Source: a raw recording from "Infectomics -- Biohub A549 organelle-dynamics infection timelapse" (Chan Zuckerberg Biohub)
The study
Live A549 human lung adenocarcinoma cells carrying a fluorescent organelle reporter and a viral-infection sensor are imaged in 3D over time on a label-free and light-sheet microscope (Mantis), uninfected or infected with Zika or dengue virus. With this marker, 12 uninfected and 12 dengue (MOI 5) fields are listed.

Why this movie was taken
It is one uninfected control field (well B4, no virus or vehicle added), for comparison with infected wells. Nobody chose it for what it shows, and it may be uneventful. Top panel: fluorescence, green = SEC61B (endoplasmic reticulum), magenta = mCherry viral sensor. From general knowledge, not the record, such sensors are anchored in the endoplasmic reticulum and move into the nucleus once cut by the viral protease. Bottom panel: label-free phase of the same field, one plane. 0.182 µm per pixel; 50 frames, 26.6 min apart, 3.5 to 25.24 h after the other wells were infected. Fluorescence is a projection that may not span the cells' whole depth, shown with gamma 0.7 and fixed contrast; the brightest parts can saturate. Bleaching, drift and focus are uncorrected. Fields of one well may overlap.

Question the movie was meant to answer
Without virus, how do the endoplasmic reticulum marker, the sensor's location and brightness, and the cells' shape, position and number behave over about 22 h?

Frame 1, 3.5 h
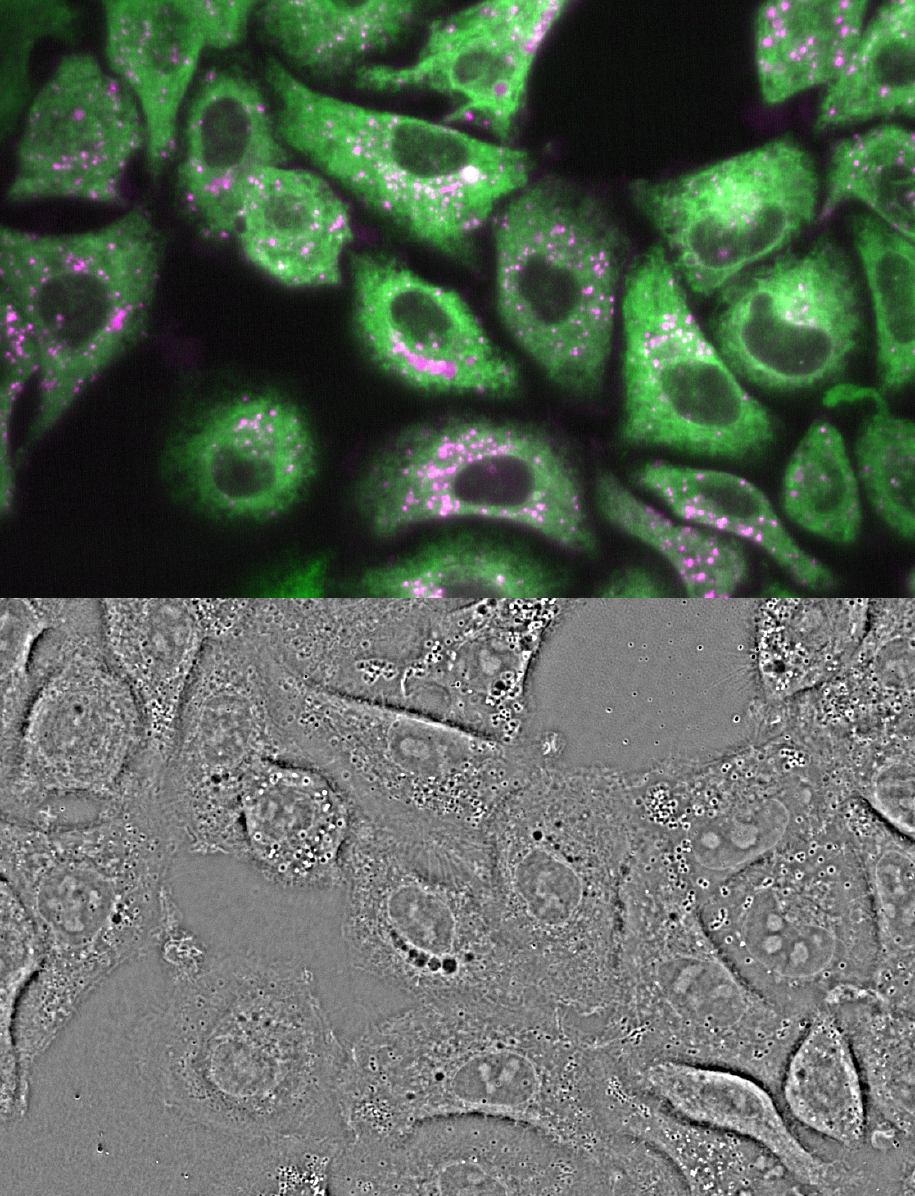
These A549 cells, a lung adenocarcinoma line, form a patchy epithelial layer and carry two reporters. SEC61B is a tail-anchored subunit of the channel that feeds new proteins into the endoplasmic reticulum (ER), so it maps that membrane network. The mCherry sensor should stay outside the nucleus until a flavivirus protease cuts it. With no virus here, the film tests how much both signals, and the cells themselves, vary on their own.

At 3.5 h the cells look like an attached, interphase population. The ER fills the cell bodies, outlines several nuclei, and is densest beside the nucleus; in one cell it packs into the concavity of a kidney-shaped nucleus. Phase shows prominent nucleoli and thin margins spreading beyond the obvious SEC61B signal, where the ER is probably sparse or outside the projected depth. Neighbours differ in reporter level, as expected if expression varies from cell to cell.

The nuclei remain largely free of sensor, consistent with no cleavage. Yet much of it sits in puncta, often clustered near the nucleus, rather than only following the ER. These are probably lysosomes or autophagic bodies, where acid-resistant mCherry outlasts degraded protein, although aggregates are possible. Puncta therefore belong to the uninfected baseline. No cell is clearly in mitosis.

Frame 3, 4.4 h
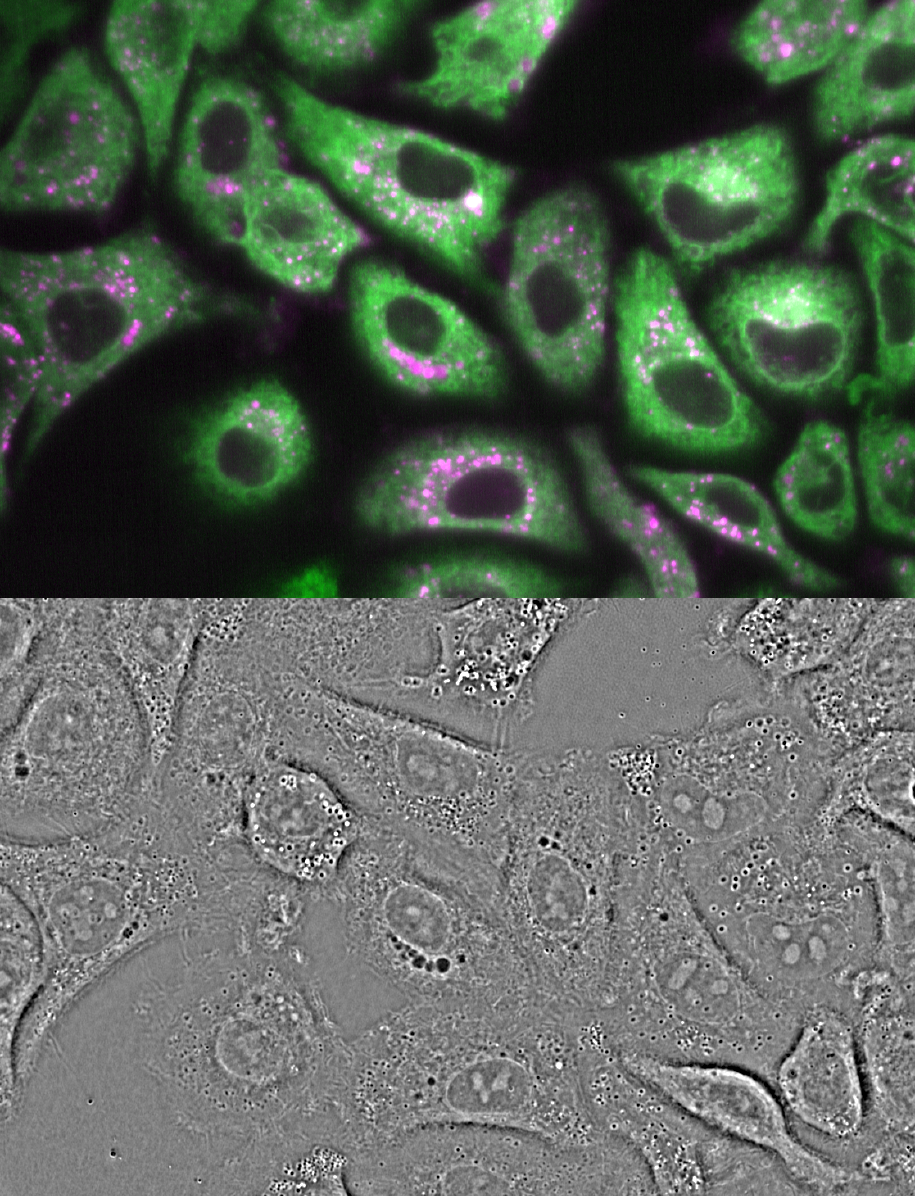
These A549 cells are mostly crawling and reshaping within an intact, uninfected layer; none clearly rounds up to divide or dies. The cell at the left edge pushes a thin margin into the neighbouring gap, and SEC61B-labelled ER extends into that side, while the cell bordering the upper gap withdraws a process and leaves thin strands that are probably retraction fibres. This is ordinary actin-driven protrusion and detachment, with the ER remodelling to fit.

Sensor puncta change position inside the arched cell but stay clustered beside its nucleus at a steady mean distance, about 9.5 µm from the nuclear centre, so they shuffle locally rather than gather; probably they are vesicles held near the centrosome by microtubule transport. Elsewhere a sensor crescent lies along a nucleus, overlapping a row of sharply outlined vesicles up to about 2.5 µm wide. That favours membrane-bound storage over loose aggregates. The vesicles have the opposite phase contrast to dense nucleoli, so they may be fluid-filled endolysosomes, but an out-of-focus lipid body could look alike.

Dense ER still fills the nuclear indentation, and a neighbour now shows a similar one. Nuclei gain no convincing sensor; the arched cell's faint nuclear haze may be out-of-focus light.

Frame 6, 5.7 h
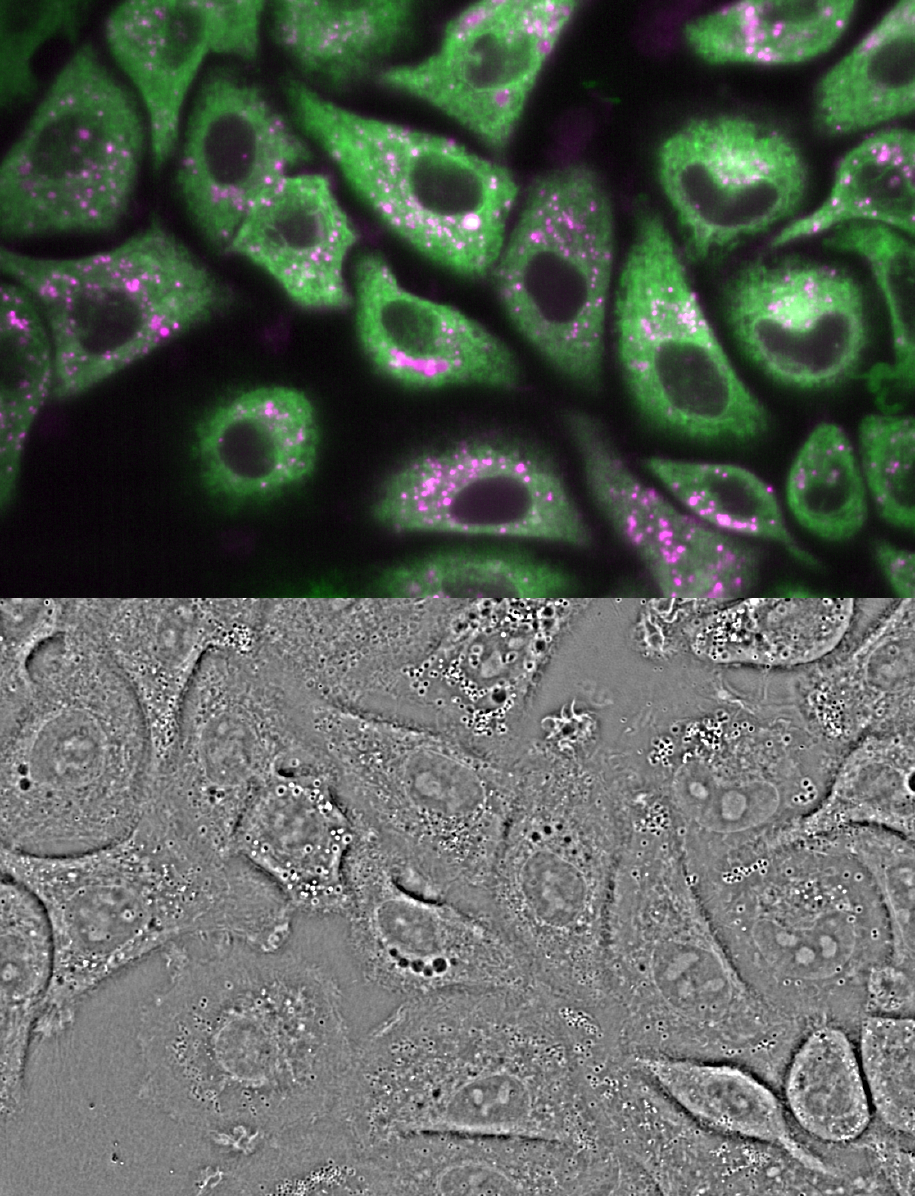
The A549 cells keep migrating, and no cell divides or dies. The left-edge cell pulls in the long process bordering the lower gap while extending along its neighbours, and the cell beside the upper gap, retracting earlier, now advances its ER-filled end into it.

The two cells with kidney-shaped nuclei become more compact in the SEC61B view, and their nuclei curve more deeply around dense ER. Phase still shows spread margins, so this is not mitotic rounding; probably the centrosome, Golgi and ER crowd the indentation.

Small, crumpled structures come and go at free edges, probably actin-driven membrane ruffles. Several coincide with faint sensor-channel haze lacking obvious SEC61B, perhaps sensor or freed mCherry outside the ER, though autofluorescence is possible.

In the arched cell, individual puncta keep changing places while the cluster as a whole stays just as close to the nucleus, as expected if motile vesicles are continually recaptured near the centrosome. The crescent beside the row of large vesicles persists. Nuclei still show no convincing sensor gain.

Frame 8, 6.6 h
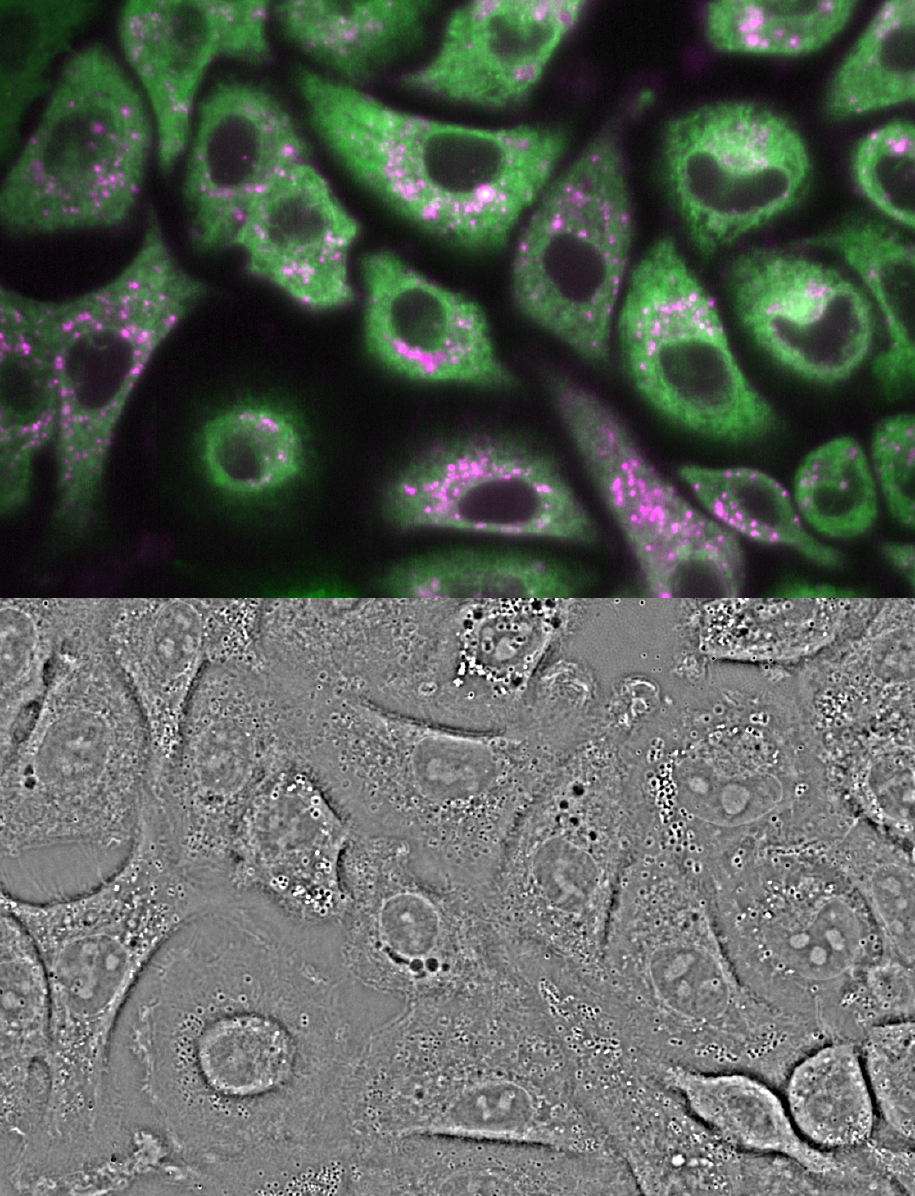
The uninfected A549 cells are redistributing their volume and swapping contacts by crawling. The lone cell in the lower gap takes on a fried-egg shape: its centre becomes a sharply bounded dome in phase, beginning by 6.2 h, while a broad, thin lamella stays spread around it. SEC61B-labelled ER tightens into a ring around a still-distinct nucleus. The cell has probably drawn its thicker cytoplasm inward by cortical contraction; early mitotic rounding is possible, but the spread margin and ER-free nucleus argue that it has not entered mitosis.

The left-edge cell reverses its earlier withdrawal, sending an arm with a ruffled tip back along the lower gap at 6.2 h and becoming slender. The slender cell near the kidney-shaped nuclei loses its long tail between 6.2 and 6.6 h, a fast step suggesting adhesion release. A central cell extends a tapered process toward the upper gap.

Kidney-shaped nuclei and the sensor crescent persist, and no nucleus gains convincing sensor.

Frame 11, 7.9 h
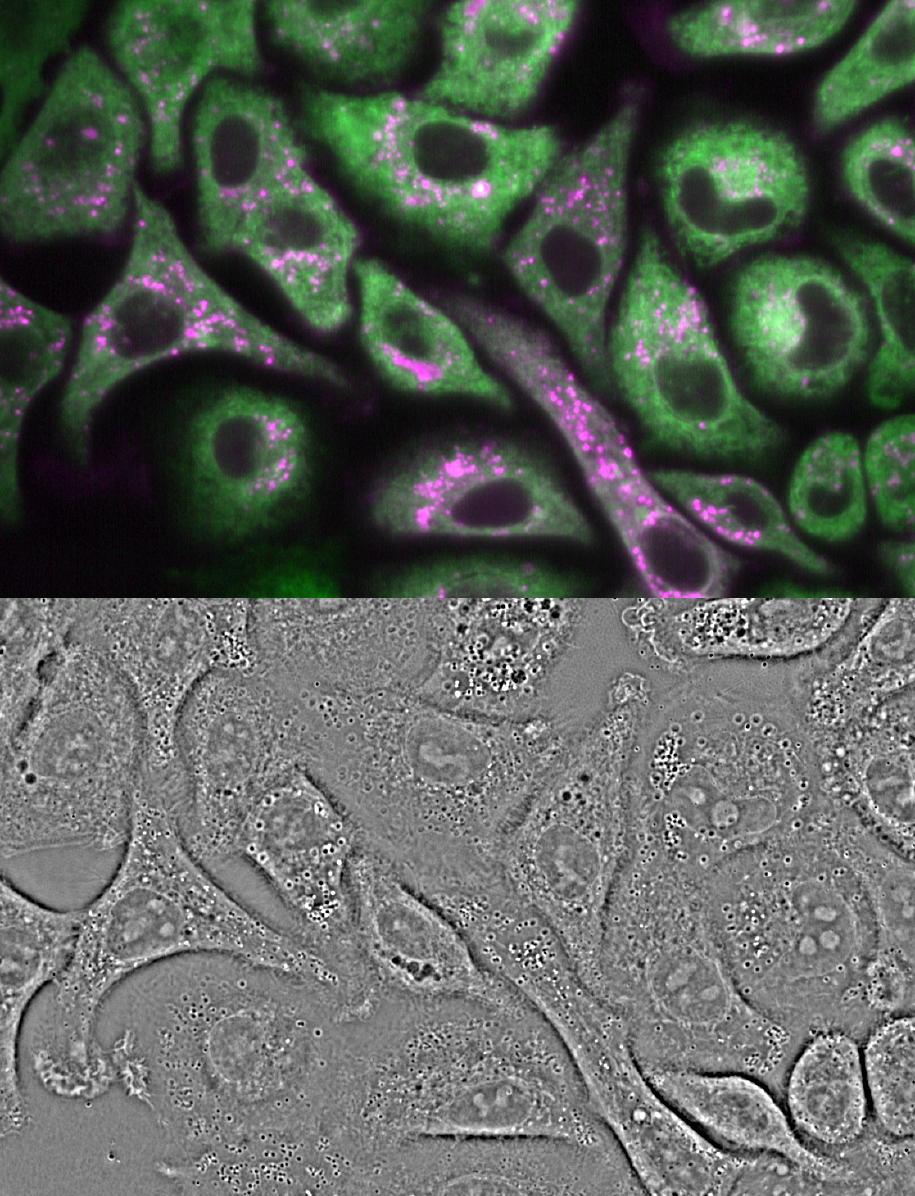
The uninfected A549 cells keep reshaping, and the domed cell in the lower gap flattens again without dividing. Its sharp rim fades and SEC61B-labelled ER spreads outward from its tight ring, while sensor puncta collect beside the intact nucleus. This weakens the early-mitosis alternative and favours a transient contraction.

The left-edge cell draws back its lower arm at 7.0 h, leaving fans of probable retraction fibres. It then sends a long process toward the central cells and, by 7.9 h, a ruffle-tipped arm back into the gap, becoming three-pronged. The sensor-rich cell from below elongates between neighbours, its puncta strung along its axis, probably on microtubules.

In the lower kidney-shaped nucleus, the indentation turns from upward to sideways, mostly by 7.0 h, and the dense ER moves with it. The nucleus and the centrosome–Golgi region are probably rotating together. The upper one looks split at 7.5 h, but only through focus: its lobes reconnect at 7.9 h.

No nucleus gains lasting sensor signal.

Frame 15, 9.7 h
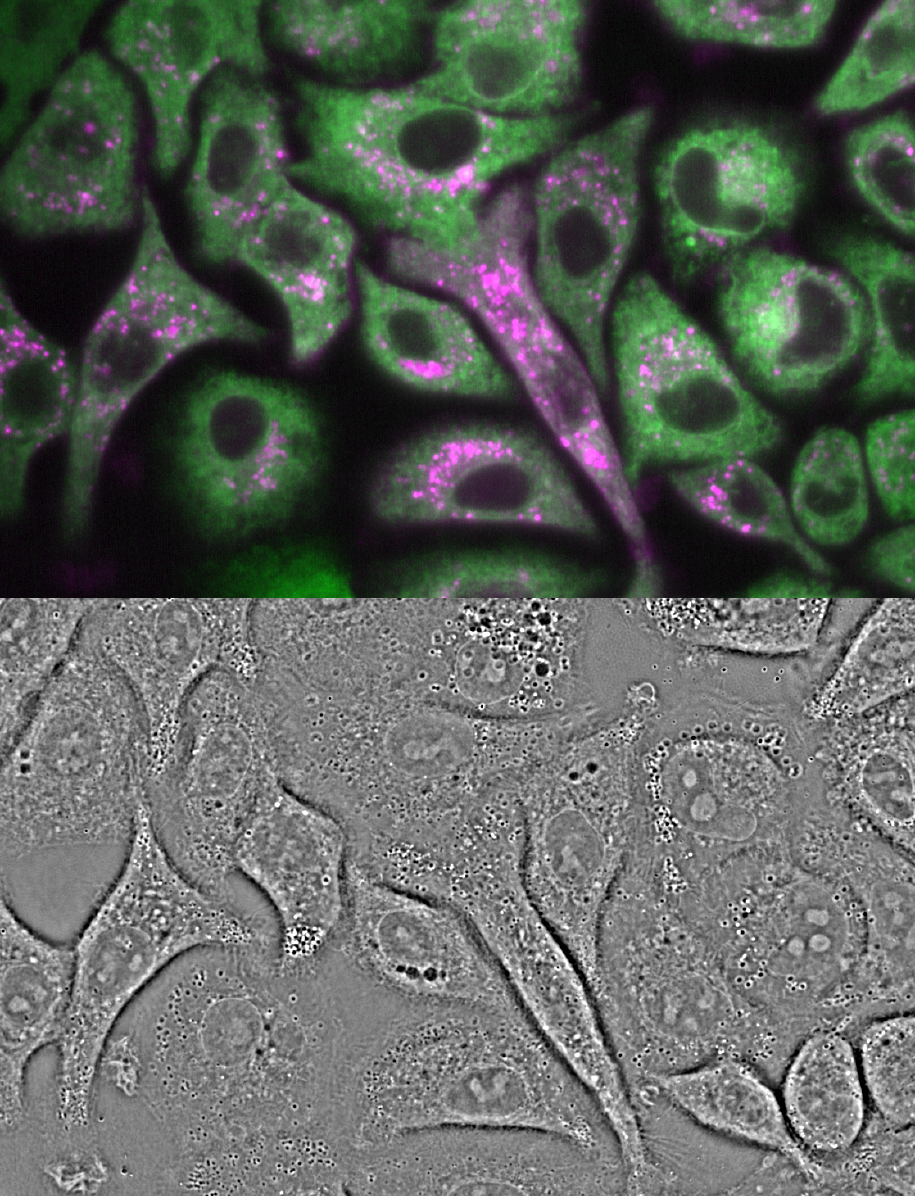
The uninfected, sensor-rich A549 cell is migrating between its neighbours toward the central arched cell. Its front broadens by 8.8 h, then forks by 9.7 h where it meets that cell, with one branch on each side of the contact. Its nucleus advances about two nuclear lengths and its rear narrows to a tail between 9.3 and 9.7 h. Actin-driven protrusion probably leads while actomyosin contraction pulls nucleus and rear forward; the fork probably reflects the front dividing around an obstacle. Puncta concentrate near the fork, with another group behind the nucleus. The nucleus darkens less by 9.7 h, but overlying cytoplasm in the narrowed cell could explain this, so it is not evidence of cleavage.

The left-edge cell loses its long process by 8.4 h, becomes slender, then extends a shorter one again. The upper kidney-shaped nucleus turns its indentation sideways late, with dense ER still beside it. The formerly domed cell stays flattened, and no cell clearly divides or dies.

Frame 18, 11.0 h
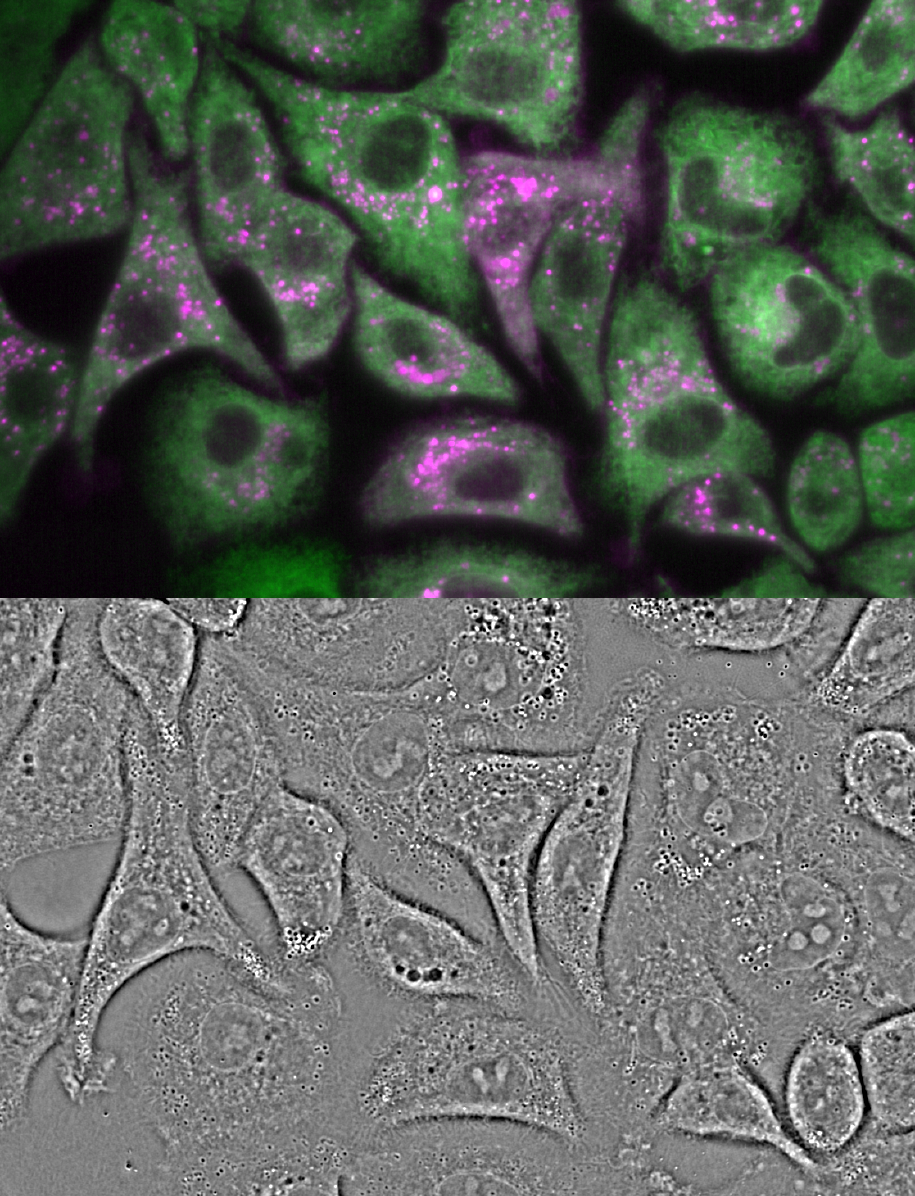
The uninfected, sensor-rich A549 cell resolves its fork: one branch wins and the other is withdrawn. Both branches persist at 10.2 h, but by 10.6 h the one beneath the arched cell has largely gone, while the other widens and by 11.0 h overlaps the upper arm of its slender neighbour, above or below it. The nucleus and puncta advance too, and the tail shortens, leaving thin probable retraction fibres. Competition for actin and membrane tension probably favoured one front, with actomyosin contraction freeing the rear. The arched cell's SEC61B-filled body then spreads down the side its competitor vacated.

The migrating cell's nucleus is clearer at 10.2 h, supporting overlying cytoplasm as the cause of its earlier haze. At 11.0 h many nuclei look hazier in SEC61B as well, suggesting a focus change rather than sensor cleavage.

The left-edge cell broadens its upper process while shortening its lower arm. The sensor crescent persists, and no cell clearly divides or dies.

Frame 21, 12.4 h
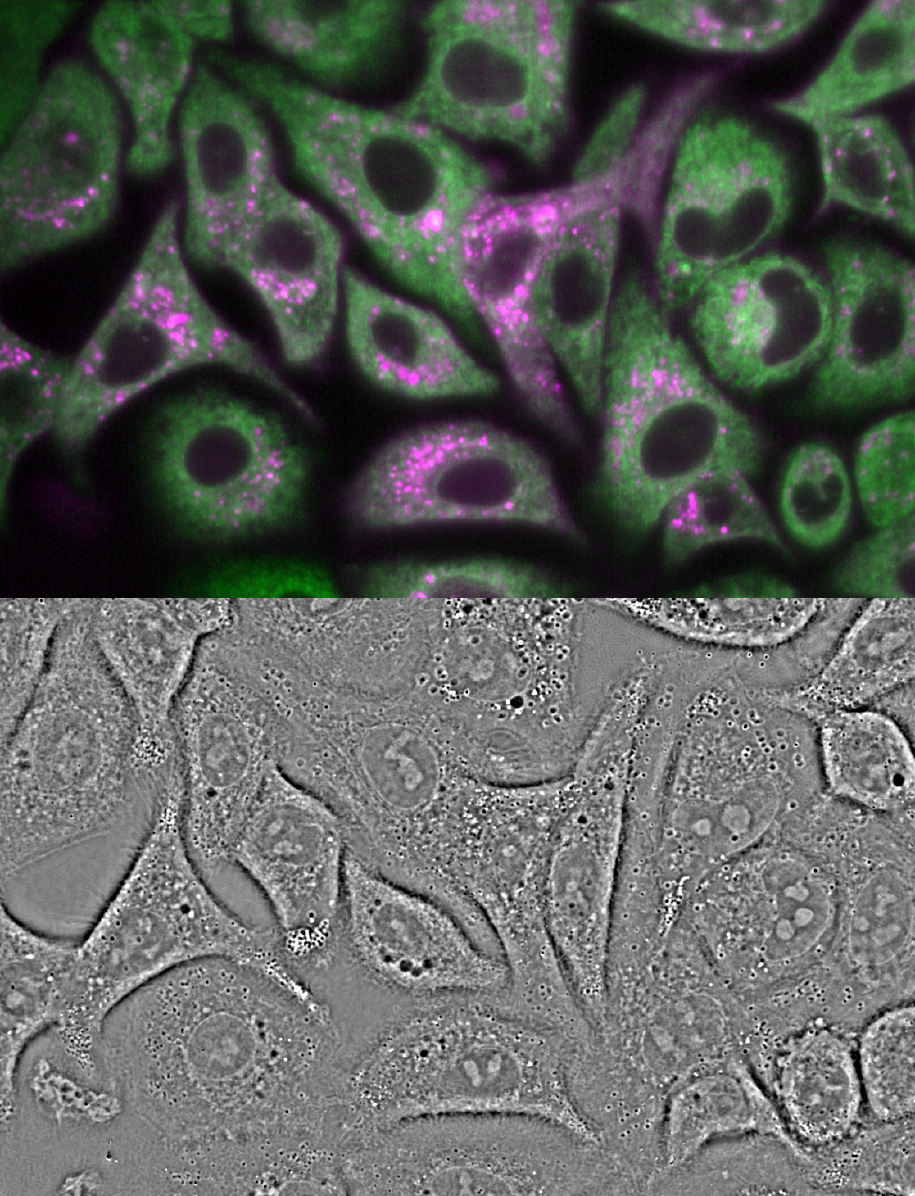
The sensor-rich A549 cell stops advancing and stretches between two ends. Its winning branch passes the slender neighbour by 11.9 h and grows along the upper kidney-nucleus cell toward the upper gap, but its nucleus barely moves. The tail, which had been thinning, broadens and lengthens again, with puncta entering it by 12.4 h. Renewed rear protrusion is probably opposing the front, so traction no longer moves the cell body.

The left-edge cell narrows its broad upper process to a point by 11.5 h, then reaches up again, so a tapered process still stands there at 12.4 h. Its lower arm shortens to a stub with ruffles beyond it, while a long side process stays along the formerly domed cell. Its puncta cluster on one side of the nucleus, probably by microtubule transport.

The small oval cell at lower right develops a scalloped, bleb-like margin by 11.5 h, suggesting cortical contraction. Its indented nucleus still excludes SEC61B, so neither mitosis nor death is established.

Most nuclei become clearer again, supporting focus as the cause of the 11.0 h haze; focus may also exaggerate the formerly domed cell's tighter ER ring. No nucleus shows convincing sensor entry.

